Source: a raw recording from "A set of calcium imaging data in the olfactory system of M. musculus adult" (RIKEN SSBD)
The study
In vivo two-photon GCaMP imaging at several levels of the adult mouse olfactory system, comparing activity during nasal airflow (natural breathing, artificial sniffing or continuous flow) and during odors at several dilutions.

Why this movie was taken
It is one of a series of benzaldehyde and valeraldehyde trials under continuous or periodic airflow; it was not chosen for what it shows. This trial is labelled benzaldehyde 1:100 with continuous airflow in place of sniff pulses (inferred from file labels; the odor itself may be pulsed). The signal is from mitral/tufted cells, probably their dendrites in glomeruli (inferred); GCaMP variant not recorded. Both panels show the same 509 x 24 µm strip, 0.66 µm per displayed pixel. Top: fluorescence in gray. Bottom: dF/F against the 47-52 s mean: black no change, red +30%, yellow +80%, white +150% or more, blue -25%, cyan -50%. There are 207 frames, 0.106 s apart, each the mean of 3 scans, covering 47.0-68.8 s of a 76 s recording. Odor onset is not recorded; about 54 s is inferred from sampled trials of the series. Offset is unknown. There is no motion or bleaching correction, the detector offset is not subtracted, and the dF/F is blurred (4 µm), so shifts of the tissue can mimic signal changes.

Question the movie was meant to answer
Does fluorescence along the strip change during the recording, and if so where, when and in which direction?

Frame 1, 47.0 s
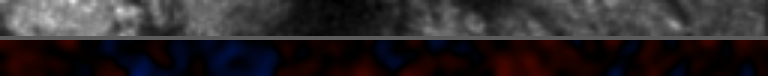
Mitral and tufted cells are the output neurons of the olfactory bulb, and the GCaMP here is probably in the apical tufts they send into glomeruli. In each glomerulus, axons from sensory neurons sharing one odorant receptor release glutamate onto these tufts; depolarization and spikes bring in calcium, and GCaMP brightens. Periglomerular and granule cells inhibit the same neurons, so an odor can raise calcium in some glomeruli and lower it in others. Other work shows that sensory neurons also respond to air pressure and that sniffing paces their input. Continuous airflow removes that pacing, so this trial probes what benzaldehyde does to bulb output without imposed sniff pulses.

The strip probably crosses several glomeruli: brightly labelled, granular neuropil fills one end, dimmer neuropil occupies the middle and other end, and a dark gap between them is perhaps a vessel or a region with few labelled dendrites. Resting brightness reflects expression and depth as well as calcium, so it does not rank activity.

The cells appear to be at baseline, before the inferred odor onset. Weak rises and falls are scattered across the strip, with no territory changing strongly as a unit; ongoing activity, noise or slight tissue movement could each produce them.

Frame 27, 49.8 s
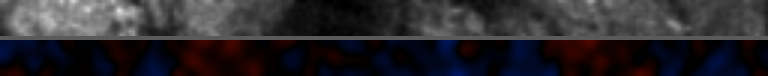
The tufts show no lasting change and remain at baseline, with no sign of an odor response. The flicker does have some spatial order, though. The neuropil between the brightly labelled end and the dark gap brightens and dims almost as one patch, reversing within about half a second. It dips most clearly near 49.3 s, by about 10%, and is up to 9% above its mean by 49.8-50.0 s. This refines the earlier note: the fluctuations are weak, but some do follow a territory.

The patch may be one glomerulus. In other work, the mitral and tufted cells of a glomerulus are coupled by gap junctions and shared glutamate, and external tufted cells burst rhythmically, so their calcium can fluctuate together without odor. A dimmer territory beyond the gap also fluctuates, but not in step, which argues against a uniform brightness change. The landmarks stay in place to within about 0.1 µm sideways; slight focus shifts cannot be excluded.

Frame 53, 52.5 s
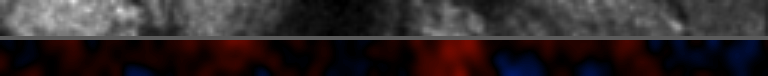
The mitral and tufted cells are still at baseline: their calcium fluctuates glomerulus by glomerulus, and no territory has moved to a new level. The putative glomerulus before the dark gap keeps reversing. It is about 8% above its mean near 51.0 s, back to about +5% near 51.8 s after a brief dip, 7% below at 52.1 s and about 5% above again by 52.5 s. This fits the intermittent shared bursting suggested earlier, without proving it.

Just beyond the gap, another territory goes from about 5-7% below its mean at 51.6 s to +8% at 52.0 s, slips back below it at 52.2 s and returns to +9% by 52.5 s. It includes a rounded profile about 12 µm wide, possibly a tufted or periglomerular-layer cell body. The rise is no larger than the swings already seen before the gap and has already reversed once, so it is probably spontaneous flicker. The small dome-shaped patch beside it is only a few percent low, which is too little to suggest lateral inhibition.

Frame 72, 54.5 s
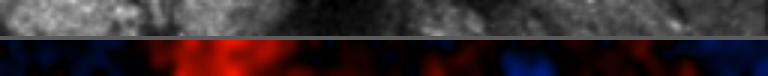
The mitral and tufted cells of one putative glomerulus, the territory before the dark gap, have probably begun responding to benzaldehyde. Their calcium kept reversing until 53.9 s, when it was about 5% below its mean. It was slightly raised at 54.2 s, within the usual flicker, passed the largest pre-odor swing at 54.4 s and averaged about +20% by 54.5 s across roughly 70 µm, a plausible width for one glomerulus. The timing fits the inferred odor onset near 54 s. Convergent receptor input, amplified by the tufts' shared glutamate and gap junctions, would raise them together this fast. A large spontaneous burst remains possible until the rise is seen to last.

The brightly labelled end stays near baseline and the territory beyond the gap within its flicker, so the response is local, and a uniform brightness change cannot explain it. The tissue landmarks also hold their places.

The rise beyond the gap had gone by 52.8 s, which supports a transient fluctuation rather than odor drive. The dome-shaped patch beside it remains within a few percent of its mean overall.

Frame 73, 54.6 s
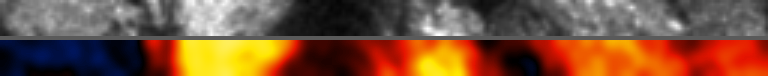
The mitral and tufted cells of several glomeruli are now responding, almost certainly to benzaldehyde. In the 0.1 s since the last frame, calcium in the territory before the dark gap climbed from about +20% to +85%. The territory just beyond the gap went from near baseline to about +65%, and the neuropil toward the far end rose by roughly 30-50%. Such joint recruitment makes a spontaneous burst in one glomerulus unlikely, and it broadens the earlier reading of a local response. A shift of a micron or two could not produce it.

The first territory leads by about one frame, perhaps because its receptor binds benzaldehyde more strongly, so its sensory neurons reach threshold sooner. In a repeat trial, however, the two gap-side territories rose together and only the far ones lagged, so the lead here may include a spontaneous rise. Glomerulus-specific onset latencies spread over about 150 ms in other work [PMC6397951].

The brightly labelled end is about 5% below its mean. Lateral inhibition is possible there, but the dip is at the edge of baseline flicker. The dome-shaped patch beyond the gap is still near its mean.

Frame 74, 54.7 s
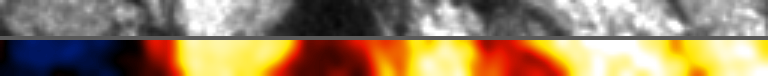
The mitral and tufted cells of the responding glomeruli are still being driven upward, and those toward the far end are now climbing fastest. Their calcium signal rose from roughly +30-50% to about +130% or more in 0.1 s, overtaking the territory before the dark gap, which slowed to about +110%. The territory just beyond the gap reached a similar level. The first to respond is therefore not the strongest, which weakens my suggestion that its lead reflected higher receptor affinity; odor access to its sensory neurons or local inhibition could also set latency. Resting calcium and GCaMP's nonlinearity affect these percentages, too.

A narrow, less activated seam along a dark border divides the far neuropil, so it probably contains two glomeruli. The dome-shaped patch beyond the gap is only now starting to rise, to about +25-30%, so it lags its neighbours by at least 0.1 s; light spreading from them could add to this.

The brightly labelled end remains about 5% below its mean, so its cells show no excitation yet; inhibition is possible but unproven.

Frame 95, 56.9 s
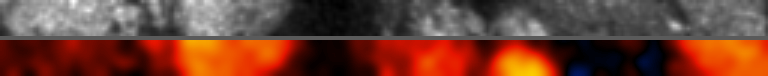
The mitral and tufted cells are now driven in pulses. Calcium in the gap-side and outermost territories peaks near 54.8, 55.4, 56.0 and 56.6 s and sinks between, so the +30-50% at 56.9 s is a trough, not waning drive. The 0.6 s cycle was absent before the odor, recurs in a repeat trial and matches the artificial sniff interval used elsewhere in the series, so the odor itself is probably pulsed.

In the nearer of the two far territories, calcium falls from about +137% to baseline by 55.5 s and then gains only about 10% per pulse, while its outer neighbour still peaks above +110%. They are therefore separate glomeruli, and odor ending cannot explain the collapse. Fast adaptation at high odor concentration has been traced to the sensory neurons [PMC4585128]; periglomerular inhibition remains possible.

The dome-shaped patch peaks near +80-100% at 55.1 s and keeps responding, so its signal is its own. The brightly labelled end responds too: after its dip it jumps to +23% at 55.1 s, then rises about 10% with each pulse. Both lag the gap-side cells by 0.2 s, through delayed excitation or brief inhibition and rebound. Sideways tissue motion on this cycle stays under 0.1 µm at the brightly labelled end, so movement explains it poorly.

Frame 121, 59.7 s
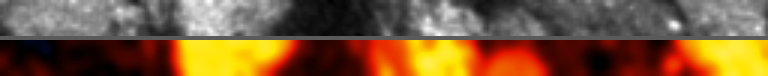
The mitral and tufted cells flanking the dark gap and in the outermost territory follow five more odor pulses, peaking near 57.3, 57.9, 58.5, 59.1 and 59.7 s. Calcium swings between about +80-110% at the peaks and +30-40% in the troughs. The peaks shrink by roughly a fifth over this interval, which suggests slow adaptation of the sensory neurons or gradual depression at their synapses, while the elevated troughs fit calcium that does not clear fully between pulses.

The cycle holds at 0.60 s without drifting. Breathing is an unlikely pacer, because neither this trial nor its repeat shows the rhythm before the odor.

The dome-shaped patch and the brightly labelled end keep rising about 0.2 s after the others, by the same delay each time. Their opposed look is therefore a fixed lag in the response, through later excitation or phasic inhibition, rather than an exchange caused by movement.

The nearer far territory is not silent: it gains about 10% with each pulse, some 0.1 s late, so its sensory input is strongly reduced but not lost. The narrow tissue beside the brightly labelled end, raised about 20% at odor onset, is slowly losing that signal.

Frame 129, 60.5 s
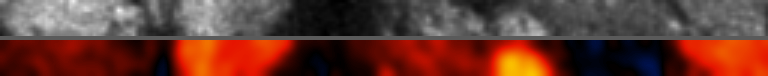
The responding mitral and tufted cells answer a tenth odor pulse, and their signal then falls unusually far. The territories flanking the dark gap sink after the 59.7 s peak, recover to about +80% near 60.3 s and drop by 60.5 s to about +37% before the gap and +19% just beyond it. The outermost territory does the same, ending near +38%. The value beyond the gap is already lower than in any earlier trough.

Ten peaks at a fixed 0.6 s spacing fit a stimulus delivered by valve better than breathing. In companion trials with periodic airflow the same glomeruli cycle at 0.6 s even before the odor, whereas here the rhythm came with the odor.

The dome-shaped patch and the brightly labelled end peak again near 59.8 and 60.5 s, about 0.2 s after the others, as in every previous cycle. The nearer far territory still gains about 10% around 59.8 and 60.4 s and then returns to its mean, so its cells continue to receive a weak pulse.

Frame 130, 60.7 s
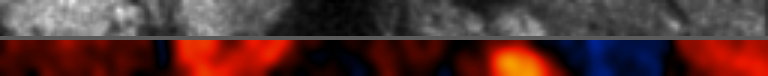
The mitral and tufted cells are losing signal when the next pulse should be lifting them. In 0.1 s, the territory just beyond the dark gap falls from about +19% to near baseline, the territory before the gap to +27% and the outermost one to +24%. All three are now below every trough since the odor began, and on the 0.6 s cycle they should have turned upward by now. The simplest reading is that the odor pulses are ending, though one weak or late pulse could still look the same.

The dome-shaped patch also falls, from about +65% to +57% in its core. Because it lags by 0.2 s, it is only now leaving its own peak. The brightly labelled end stays about 10% above its pre-odor level. The gap-side tissue dims with its texture in place, though an axial shift cannot be excluded.

The nearer far territory is about 7% below its mean, slightly lower than at any time before the odor. Inhibition, or less spontaneous firing after its strong early response, could explain this.

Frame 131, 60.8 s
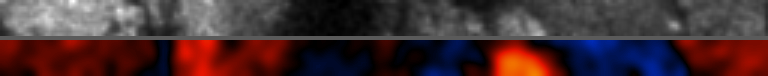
The mitral and tufted cells of the odor-driven glomeruli keep losing calcium signal, and no new pulse has lifted them. Over 0.1 s the outermost territory falls from about +24% to +14% and the territory before the dark gap from +27% to +17%, more on its gap side than at its other edge. Just beyond the gap, the signal slips slightly below the pre-odor mean, so that response is no longer visible. Less receptor input would lower firing, leaving GCaMP to follow calcium clearance. The decline now reaches lower than all earlier troughs, which favours an ending odor drive.

The uneven fall within one territory could mean its tufts differ in drive or clearance, or that focus shifted locally. The brightly labelled end holds at about +10%, so it does not share the decline.

The dome-shaped patch is still near +50% in its core, apart from its neighbours and in keeping with its lag. The nearer far territory reaches about 9% below its mean. That exceeds its pre-odor flicker, and the repeat trial shows a similar drop, so weak suppression is likely.

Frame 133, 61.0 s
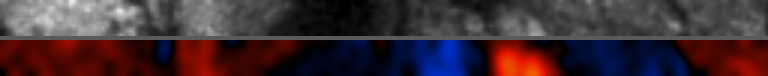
The odor pulses have probably stopped: the next peak, due near 60.9 s, does not come. The mitral and tufted cells just beyond the dark gap have gone past baseline, to about 13% below the pre-odor mean and nearly 20% below it in part of the territory. This undershoot is deeper than any baseline swing there and recurs in the repeat trial. Granule or periglomerular inhibition, or the cells' own afterhyperpolarization, could produce it by silencing their resting firing. In other work, glomeruli excited by an odor in mice are often suppressed after it ends [PMC13066794]. The rounded profile stays in place while the surrounding neuropil dims, so sideways drift is unlikely.

The other responding cells lose signal without undershooting: those before the gap and in the outermost territory settle near +10-12%, and the dome-shaped patch falls to about +37% in its core. The brightly labelled end keeps its small elevation of about 10%. The nearer far territory moves slightly back toward its mean, so inhibition is not deepening everywhere.

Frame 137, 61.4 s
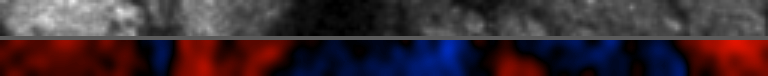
The mitral and tufted cells of the dome-shaped patch keep losing calcium signal, from about +37% to +13% in its core. Together with the fall from about +69% near 60.5 s, this halves the signal roughly every 0.35-0.4 s. That pace is plausible for calcium clearance and GCaMP unbinding once firing drops, although the variant is unknown. The patch's texture stays in place, but a focus shift could still contribute.

Just beyond the dark gap, the cells remain about 10% below the pre-odor mean without deepening. The dip has now lasted about 0.6 s, longer than any dip before the odor, which makes a true undershoot more credible.

The decline is not shared everywhere. Cells before the gap hold near +10-13%, and the outermost territory edges up from about +12% to +18% by 61.4 s. Neither rise comes on the 0.6 s cycle with the former size, so they are not further odor pulses; residual drive or spontaneous bursting could hold both above rest. The brightly labelled end also stays about 10% raised.

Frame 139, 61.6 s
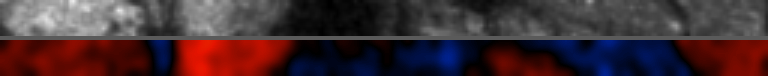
The mitral and tufted cells before the dark gap gain calcium again as a unit, from about +13% to +24% across nearly their whole territory, mostly within the first 0.1 s. Shared bursting or leftover receptor input could do this; the step is no larger than this territory's pre-odor flicker, so it is not a new response. Its outline and texture hold, though a small focus change remains possible.

The outermost territory moves the other way, from about +18% to +13%, so its small recovery at 61.4 s did not last. During the odor these two territories rose together with every pulse. Their divergence here is expected once the pulses have stopped and each glomerulus returns to its own flicker, but 0.2 s is too short to tell.

Just beyond the gap, the dip has lasted about 0.8 s but eases to about -6%, as a recovering undershoot would. The dome-shaped patch stops falling, near +10%, while the nearer far territory stays about 5% below its mean.

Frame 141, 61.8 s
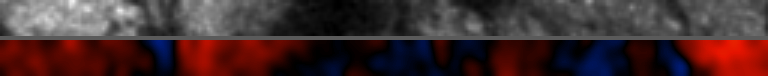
The mitral and tufted cells just beyond the dark gap return to their pre-odor mean: the dip that began near 60.8 s, about 10% on average, has gone by 61.7-61.8 s. A brief undershoot that ended as resting firing resumed would look like this. The repeat trial shows the same short dip after the odor, so a chance fluctuation or a passing focus shift is less likely, and lasting suppression is not supported.

The outermost territory climbs again as a unit, from about +13% to +25% over 0.2 s, while cells before the gap slip from about +24% to +15%. They moved oppositely in the last two intervals as well. Independent bursting of two glomeruli could do this once shared drive has gone; the exchange is too short to call alternating, and no 0.6 s rhythm is left that would point to breathing or tissue motion.

Both remain above baseline, so some weak drive probably persists there. The nearer far territory stays slightly below its mean, only more patchily.

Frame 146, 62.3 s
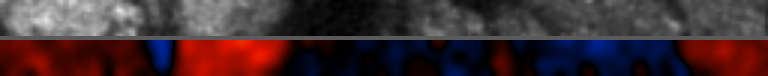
The mitral and tufted cells before the dark gap are probably still firing above their resting rate. Their calcium signal rises as a unit from about +15% to +20% by 62.0 s and about +24% by 62.3 s, longer than the previous brief rebound. If calcium here cleared as fast as in the dome-shaped patch, the signal left at 60.5 s should have nearly vanished. Lingering odor or after-firing sustained by shared glutamate could maintain it. The same slow rise occurs after the odor in the repeat trial, which makes a chance focus drift less likely.

The narrow, dim tissue between these cells and the brightly labelled end goes the other way. Its thin processes brightened by about 20% at odor onset, lost that signal steadily during the pulses and are now about 8% below rest, so they may be dendrites under growing inhibition.

The outermost territory drops from about +25% to +15%, so the exchange with the first territory has become less regular. The dome-shaped patch shrinks to a remnant near baseline. The nearer far territory is lowered by about 5%, and weak suppression is possible.

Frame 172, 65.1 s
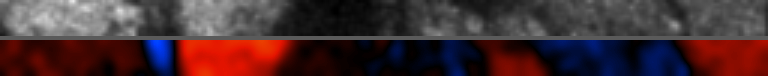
The mitral and tufted cells before the dark gap hold or slowly gain calcium instead of returning to rest: their signal moves from about +24% at 62.3 s to +30% by 65.1 s, without the 0.6 s swings seen during the odor. Calcium left from that response should have cleared by now, so lingering odor or after-firing is plausible. In other work, odor-specific glomerular activity outlasts the odor by many seconds [PMC13066794].

The narrow, dim tissue beside them keeps fading, to about 17% below rest, and its thin processes are hardly visible. The tissue on either side stays as sharp as before, and the repeat trial starts with these processes bright again and shows the same fade, so a lasting focus offset is a poor explanation. Progressive suppression of these dendrites is more likely, though a widening vessel above them is possible.

The dome-shaped patch rebounds to about +20% at 62.8 s and then varies around +10-15%. The outermost cells fall to about +5% at 63.3 s, reach about +20% at 64.7 s, then ease; this is flicker-sized, not renewed odor drive. The nearer far territory remains weakly lowered but nearly recovers at 63.7 s and briefly reaches baseline near 64.4 s.

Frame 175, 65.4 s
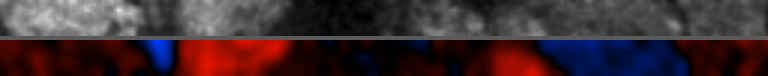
The mitral and tufted cells of the outermost territory lose most of their small remaining elevation, falling steadily from about +18% to +5% in 0.3 s, with their tissue outline in place. A lull in spontaneous bursting could do this, and the loss is within flicker. It is also faster than the roughly 0.4 s halving seen in the dome-shaped patch, so calcium clearance at that rate would not fully explain it.

The patch meanwhile rises from about +14% to +24% in its core by 65.3 s and then holds near +20%, while the nearer far territory between the two stays about 5-7% below rest. These changes are small and do not keep opposite step over the late period, so they are poor evidence for lateral inhibition or renewed drive.

Cells before the dark gap ease from about +30% to +22%, within the scatter around their raised level, and the narrow dim tissue beside them stays lowered. Their late elevation therefore persists.

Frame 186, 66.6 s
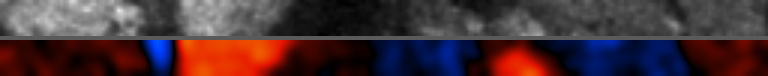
The mitral and tufted cells before the dark gap are climbing slowly: their signal goes from about +22% to +36% by 66.2 s and +38% by 66.6 s, across the whole territory and without the earlier swings. From about +15% at 61.8 s, this is a ramp over nearly five seconds, so neither calcium clearance nor waning drive alone can explain it. It is also unlike the odor onset, which took about 0.1 s per large step. The ramp recurs in the repeat trial, whereas after valeraldehyde this territory falls below rest. That odor dependence favours slowly building after-firing, perhaps sustained by shared glutamate, or lingering benzaldehyde, over focus drift.

The narrow dim tissue alongside stays about 18% low, as it also does after benzaldehyde but not after valeraldehyde. The dome-shaped patch climbs too, from about +20% to +35% in its core, and so follows the same slow recovery. Just beyond the gap, the cells dip by about 5%, recover by 66.2 s and dip again to about -8%, which is close to baseline flicker. The nearer far territory stays weakly lowered, and the outermost one shows no lasting change, near +8%.

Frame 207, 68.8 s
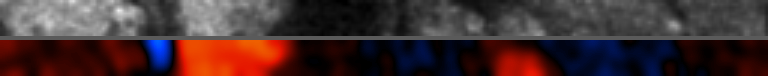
The mitral and tufted cells have settled into a steady late state: most of the strip is near its pre-odor level, while two separate territories stay raised. The cells before the dark gap slip from about +38% to +29% by 66.9 s and are back near +38% by 68.8 s, so the slow ramp I described at 66.6 s has levelled off. About 14 s after the inferred onset, and 8 s after the last pulse, this is far too long for calcium left over from the peak. Lingering odor or after-firing could sustain it; the repeat trial ends at nearly the same level, so it is a reproducible after-effect.

The dome-shaped patch wavers around +25-40% in its core, then drops to about +23%, within flicker. The brightly labelled end keeps an elevation of about 7%, and the narrow tissue beside it remains about 17% low, with its edges in place. Just beyond the gap, the cells alternate between baseline and about -8%, which argues against sustained suppression. The nearer far territory, which took part in the odor pulses only weakly after 55.5 s, is lowered by a few percent, and the outermost cells end close to baseline.

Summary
Mitral and tufted cells gather odor input in glomeruli, each fed by sensory neurons sharing one receptor, while local interneurons inhibit them. Before about 54 s, their GCaMP signal flickered by 10% or less, territory by territory. At 54.4-54.5 s the putative glomerulus before the dark gap began to rise; by 54.7 s both gap-side territories and two far ones had reached about +110-140%. The dome-shaped patch and the brightly labelled end followed about 0.2-0.3 s later, the latter after a brief dip and only to about +23%. Such fast recruitment, repeated in a second trial, almost certainly reflects benzaldehyde.

The cells then followed ten pulses at a steady 0.60 s, from 54.8 to 60.3 s, with peaks that slowly shrank. The rhythm was absent before and afterwards, so the odor was probably delivered in pulses. The nearer far territory collapsed to baseline by 55.5 s and then gained only about 10% per pulse. When the pulses stopped, signals fell within about a second, with a brief dip of about 10% just beyond the gap. By 68.8 s most of the strip was near baseline, the cells before the gap had climbed back to about +38%, the dome-shaped patch stayed modestly raised, and thin processes beside the brightly labelled end had faded by about 17%.

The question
Yes: fluorescence changes, and the dominant direction is upward. The rise spans the whole labelled strip, weakly in the brightly labelled end (about +10% per pulse, still +7% at the end). It begins at 54.4-54.5 s, is large by 54.6-54.7 s, and pulses every 0.6 s until about 60.3 s. It ends at different times: 55.5 s in the nearer far territory apart from small pulses, about 60.6-61.4 s in most others, and not before the gap, where a second slow rise runs from 61.8 to 66.6 s. Decreases are smaller: about 10% beyond the gap at 60.8-61.6 s, 5% in the nearer far territory after the odor, and a slow fade to -17% in the narrow tissue. All recur in the repeat trial, and neither the late rise before the gap nor the narrow tissue's fade appears in the same form after valeraldehyde, so general drift is unlikely; axial movement was not measured. Odor timing is inferred, and without an air-only trial the cause is not proven.

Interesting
1. The nearer far glomerulus, among the strongest at 54.7 s, collapsed within a second while its neighbours went on following the odor pulses. Fast adaptation at high concentration has been traced to sensory neurons [PMC4585128], and mitral and tufted calcium usually mirrors its glutamate input [PMC8059884]; depolarization block or strong periglomerular inhibition is also possible. I am confident of the time course, not the cause. Image sensory axons and tufts together, lower the concentration, and block GABA receptors locally.

2. The brightly labelled end and the dome-shaped patch rise 0.2 s after the other territories on every pulse, so they look opposed to them. I am confident of the fixed lag, which has no matching sideways tissue motion at the brightly labelled end, but not of its origin: late excitation or inhibition followed by rebound. Vary pulse length and spacing, and record the odor concentration at the nose.

3. After the pulses, the cells before the gap crept from about +15% to +38% while the thin processes alongside faded. Odor-specific activity outlasting an odor is known in this layer [PMC13066794]; lingering odor is the main alternative. Measure odor clearance, co-image a calcium-insensitive fluorophore, and repeat with air alone.

